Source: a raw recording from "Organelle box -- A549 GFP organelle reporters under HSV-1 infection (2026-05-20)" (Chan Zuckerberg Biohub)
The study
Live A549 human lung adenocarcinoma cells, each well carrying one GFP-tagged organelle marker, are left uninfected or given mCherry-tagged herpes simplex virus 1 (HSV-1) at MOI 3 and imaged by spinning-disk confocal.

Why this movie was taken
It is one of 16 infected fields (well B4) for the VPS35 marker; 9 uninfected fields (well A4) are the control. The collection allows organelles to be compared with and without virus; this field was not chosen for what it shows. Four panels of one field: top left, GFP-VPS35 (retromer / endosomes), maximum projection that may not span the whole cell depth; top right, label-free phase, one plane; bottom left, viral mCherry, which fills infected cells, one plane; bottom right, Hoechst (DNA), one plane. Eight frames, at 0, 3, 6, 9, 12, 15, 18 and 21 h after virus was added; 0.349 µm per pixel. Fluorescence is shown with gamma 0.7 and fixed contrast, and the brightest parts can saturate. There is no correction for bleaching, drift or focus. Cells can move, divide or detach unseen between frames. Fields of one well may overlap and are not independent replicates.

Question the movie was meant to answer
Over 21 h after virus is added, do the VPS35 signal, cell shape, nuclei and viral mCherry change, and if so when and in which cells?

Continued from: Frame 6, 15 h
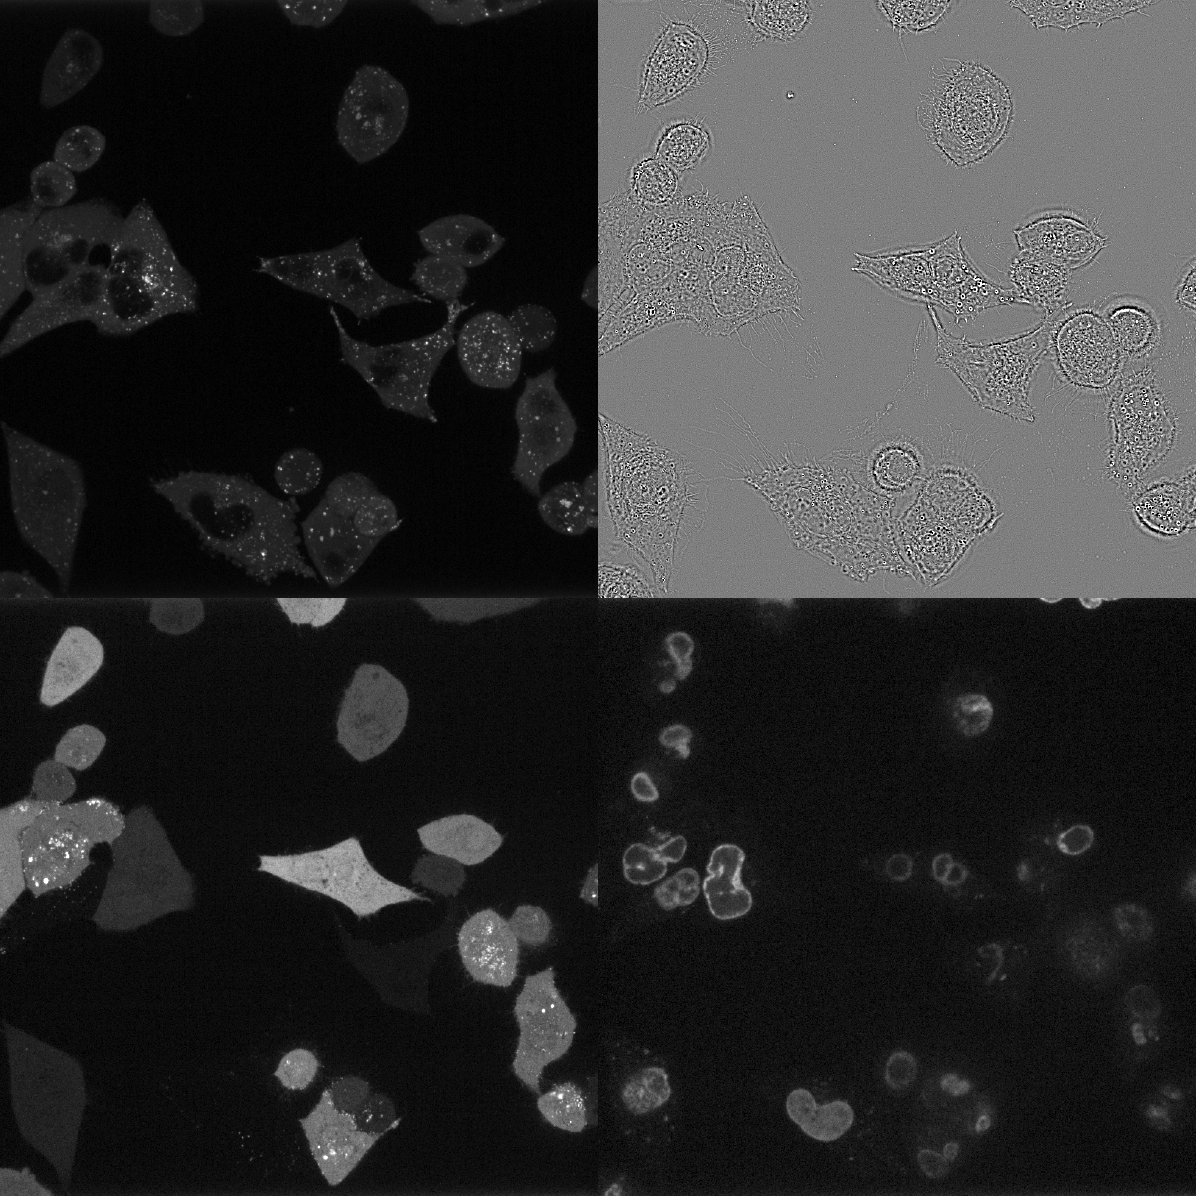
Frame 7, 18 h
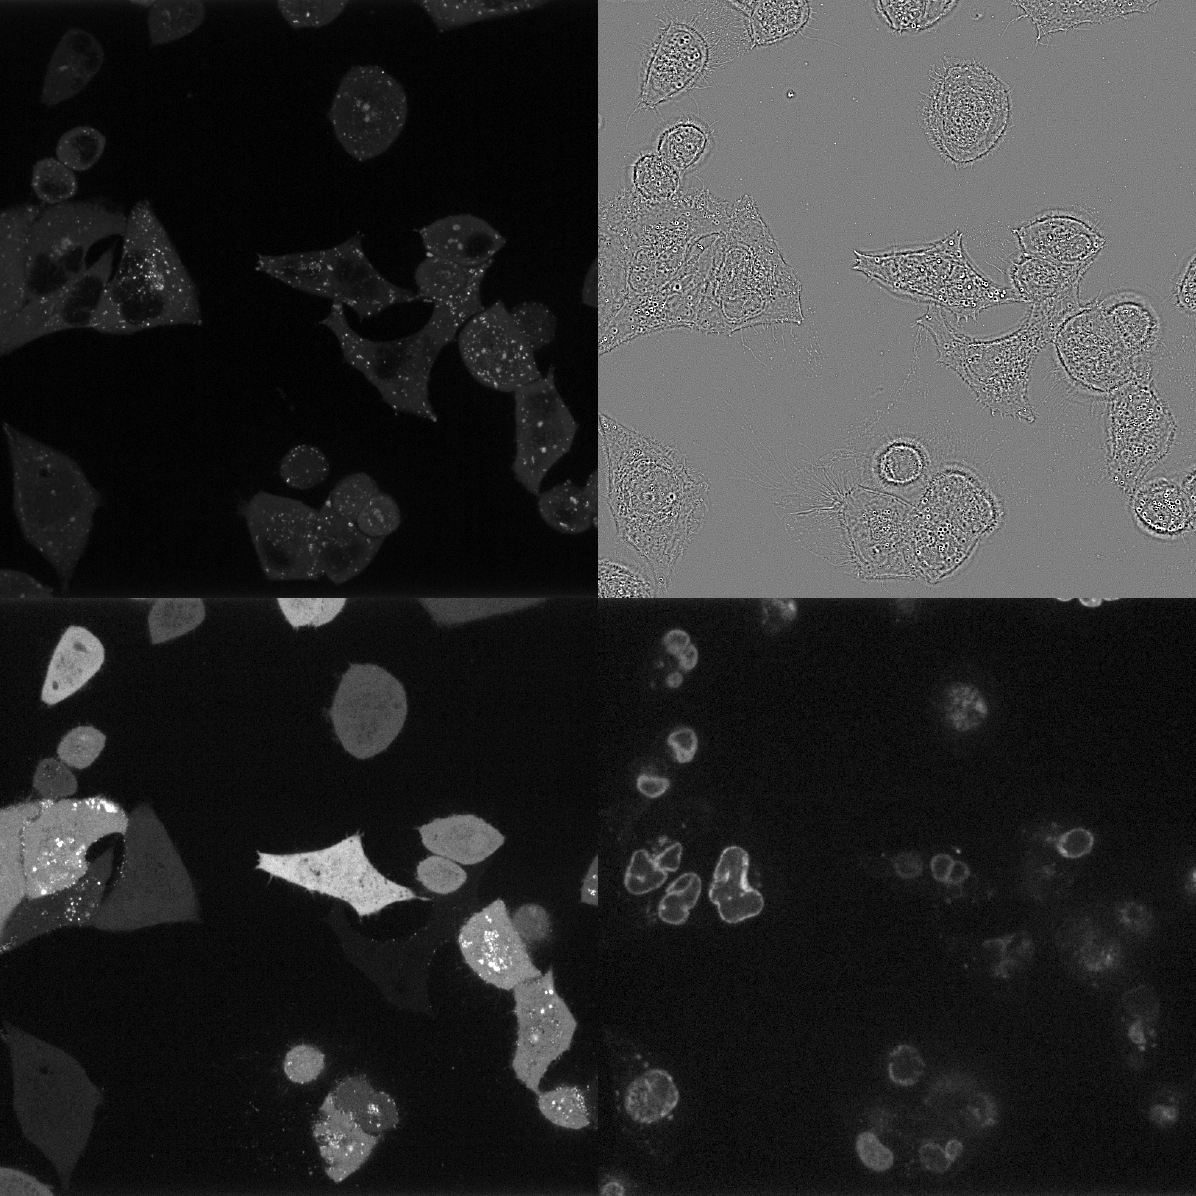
Viral gene expression is still recruiting late cells. The small cell beneath the lens-shaped one goes from faint to strong mCherry in three hours, nearly matching its neighbour, while the stretched cell brightens further. In the left group, the lower member's barely detectable haze becomes a clear diffuse signal as its several-lobed nucleus resolves into two smooth, sharply rimmed lobes with dim interiors, as expanding replication compartments would produce. Its specks grow too; they and the first trace of haze appeared together, so unlike in the middle cell their order cannot be told. Late entry or secondary spread could explain the delay. The right-hand cell, by contrast, has stopped gaining mCherry.

VPS35 puncta in that weakly positive right-hand cell remain about as numerous as before and crowd over the notch of its nucleus, and the middle cell keeps a bright patch beside its nucleus, so endosomes seem to be gathering centrally rather than simply disappearing. Puncta dim in the triangular cell as it spreads against its neighbours, although its mCherry stays very faint. Puncta persist in the formerly round, puncta-packed cell, now more angular.

The spiky cell contracts sharply, leaving a fan of retraction fibres; its nucleus compacts but stays filled. It remains without convincing mCherry, so undetected infection cannot be excluded.

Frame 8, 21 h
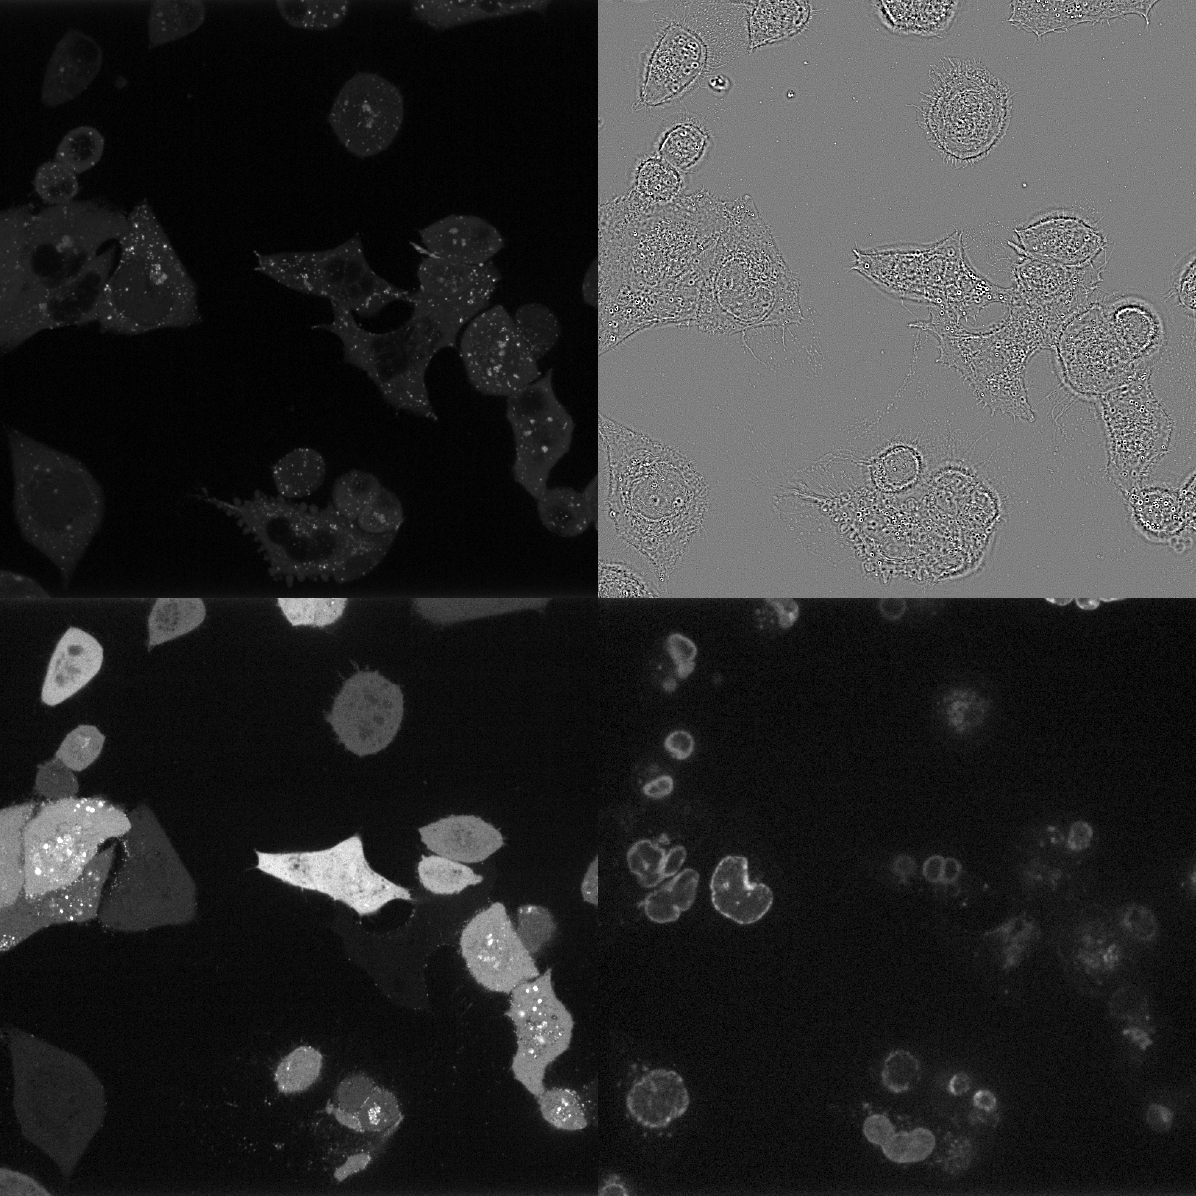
Viral gene expression is still rising in late cells: the lower member of the left group doubles its diffuse mCherry, and the small cell beneath the lens-shaped one now outshines its neighbour. The right-hand member stays weak, yet its peanut-shaped nucleus opens into a broad, notched, sharply rimmed form, consistent with expanding replication compartments and again out of step with reporter level. In this cell the VPS35 haze, kept out of the nucleus until now, becomes as bright over the nucleus as in the cytoplasm, while neighbouring nuclei still exclude it. The nuclear barrier may have weakened, although cytoplasm lying over the nucleus could contribute in a projection.

The spiky cell re-spreads with a toothed, fibre-fringed margin, its nucleus now lobed but still filled and its diffuse mCherry still undetected. The infected compact cell beside it loses most of its in-plane mCherry, yet its outline persists and mCherry remains along its edges. The spreading cell has probably pushed under it and displaced it from the plane; rupture is less likely.

mCherry-excluding spaces sharpen in the upper rounded cell and enlarge in the upper-left cell, possibly vacuoles or nuclear regions.

VPS35 puncta thin further in the left group, where the right-hand cell's brightest ones collect in its nuclear notch, but stay large in the puncta-packed cell. Retromer is therefore remodelled unevenly rather than uniformly lost. Uninfected fields keep about 85% of their puncta density over 21 h, against roughly a third here, so most of the loss goes with exposure to virus.

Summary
Retromer, marked by GFP-VPS35, sorts cargo on endosomes. HSV-1 must deliver its DNA to the nucleus and express its genes before mCherry accumulates. At 0 h the cells were mostly spread, with many VPS35 puncta, filled nuclei and no viral signal. By 3 h their margins were retracting and the island was loosening, before clear mCherry. A minority made mCherry by 6 h and most by 9 h, while late starters joined from 12 to 18 h and brightened to 21 h. Onset is therefore staggered, probably through differences in dose, entry time, events inside the nucleus or secondary spread; onset differences above 3 h between cells are known for HSV-1 (PMC5671993). From 6 h, and widely by 12 h, infected nuclei changed from filled to rimmed around dim interiors, probably as viral replication compartments displaced chromatin, as described elsewhere (PMC6832731). VPS35 puncta generally became dimmer and sparser, yet stayed large in some cells and gathered beside or over the nucleus in others. Retromer was thus reorganised unevenly. The spiky cell repeatedly contracted and re-spread without detectable diffuse mCherry, and two weakly positive cells, the lower-left and triangular ones, also re-spread.

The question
Largely answered, within the limits of one infected and one control well. mCherry clearly rises, first in a few cells (6 h), then in most (9–12 h), with late cells at 15–21 h; uninfected fields stay dark. Nuclear rims appear in mCherry-positive cells from 6–9 h and are clear from 12 to 21 h, although blurred nuclei cannot be judged; at 12 h about half of measurable nuclei were rimmed here, against 1 in more than 20 in each of three uninfected fields. Cells retract by 3 h, and the covered area falls from 44% to 24% of the field by 9 h, often in cells without detectable mCherry. Uninfected cells instead stay spread and gain area, and a second infected field retracts similarly, so contraction follows virus exposure although it does not track the reporter. VPS35 puncta per cell area fall 64% by 21 h here and 50% in the second infected field, against 15–17% in uninfected fields, where mean VPS35 brightness also drops about a quarter, probably through bleaching. The extra loss is thus associated with virus exposure, begins before strong mCherry and varies between cells.

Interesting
1. Nuclear remodelling is out of step with reporter level. The right-hand cell of the left group and the lower-left cell plateau at weak mCherry from 15 h, yet have large, rimmed nuclei by 21 h; the lower-left nucleus enlarges from about 240 to 380 µm² in outline between 15 and 21 h. At 21 h the right-hand nucleus also stops excluding VPS35 haze, perhaps through a weakened nuclear barrier. Viral DNA replication may proceed despite low reporter output. The mismatch is clear, its cause uncertain; label ICP8 and viral DNA and compare them with mCherry per cell, and test the barrier with a nuclear-excluded reporter in optical sections.

2. mCherry specks precede diffuse signal in the middle cell (specks at 9 h, haze at 12 h). They could be material taken up from its already positive neighbour, or early viral protein in lysosomes or autophagosomes. Moderate confidence in the order, low in identity; use LAMP1 and LC3 markers, frequent imaging and co-culture with infected donor cells.

3. The spiky cell keeps a filled nucleus and lacks diffuse mCherry through 21 h among infected neighbours, yet it contracts and its VPS35 puncta density falls about 70% by 15 h, far more than in uninfected fields. It may have silenced the viral genome or restricted infection, or be responding to virus contact or signals from neighbours. Moderate confidence that it is reporter-negative, low that it is uninfected; test by viral-genome FISH, ICP4 staining and interferon-response reporters.

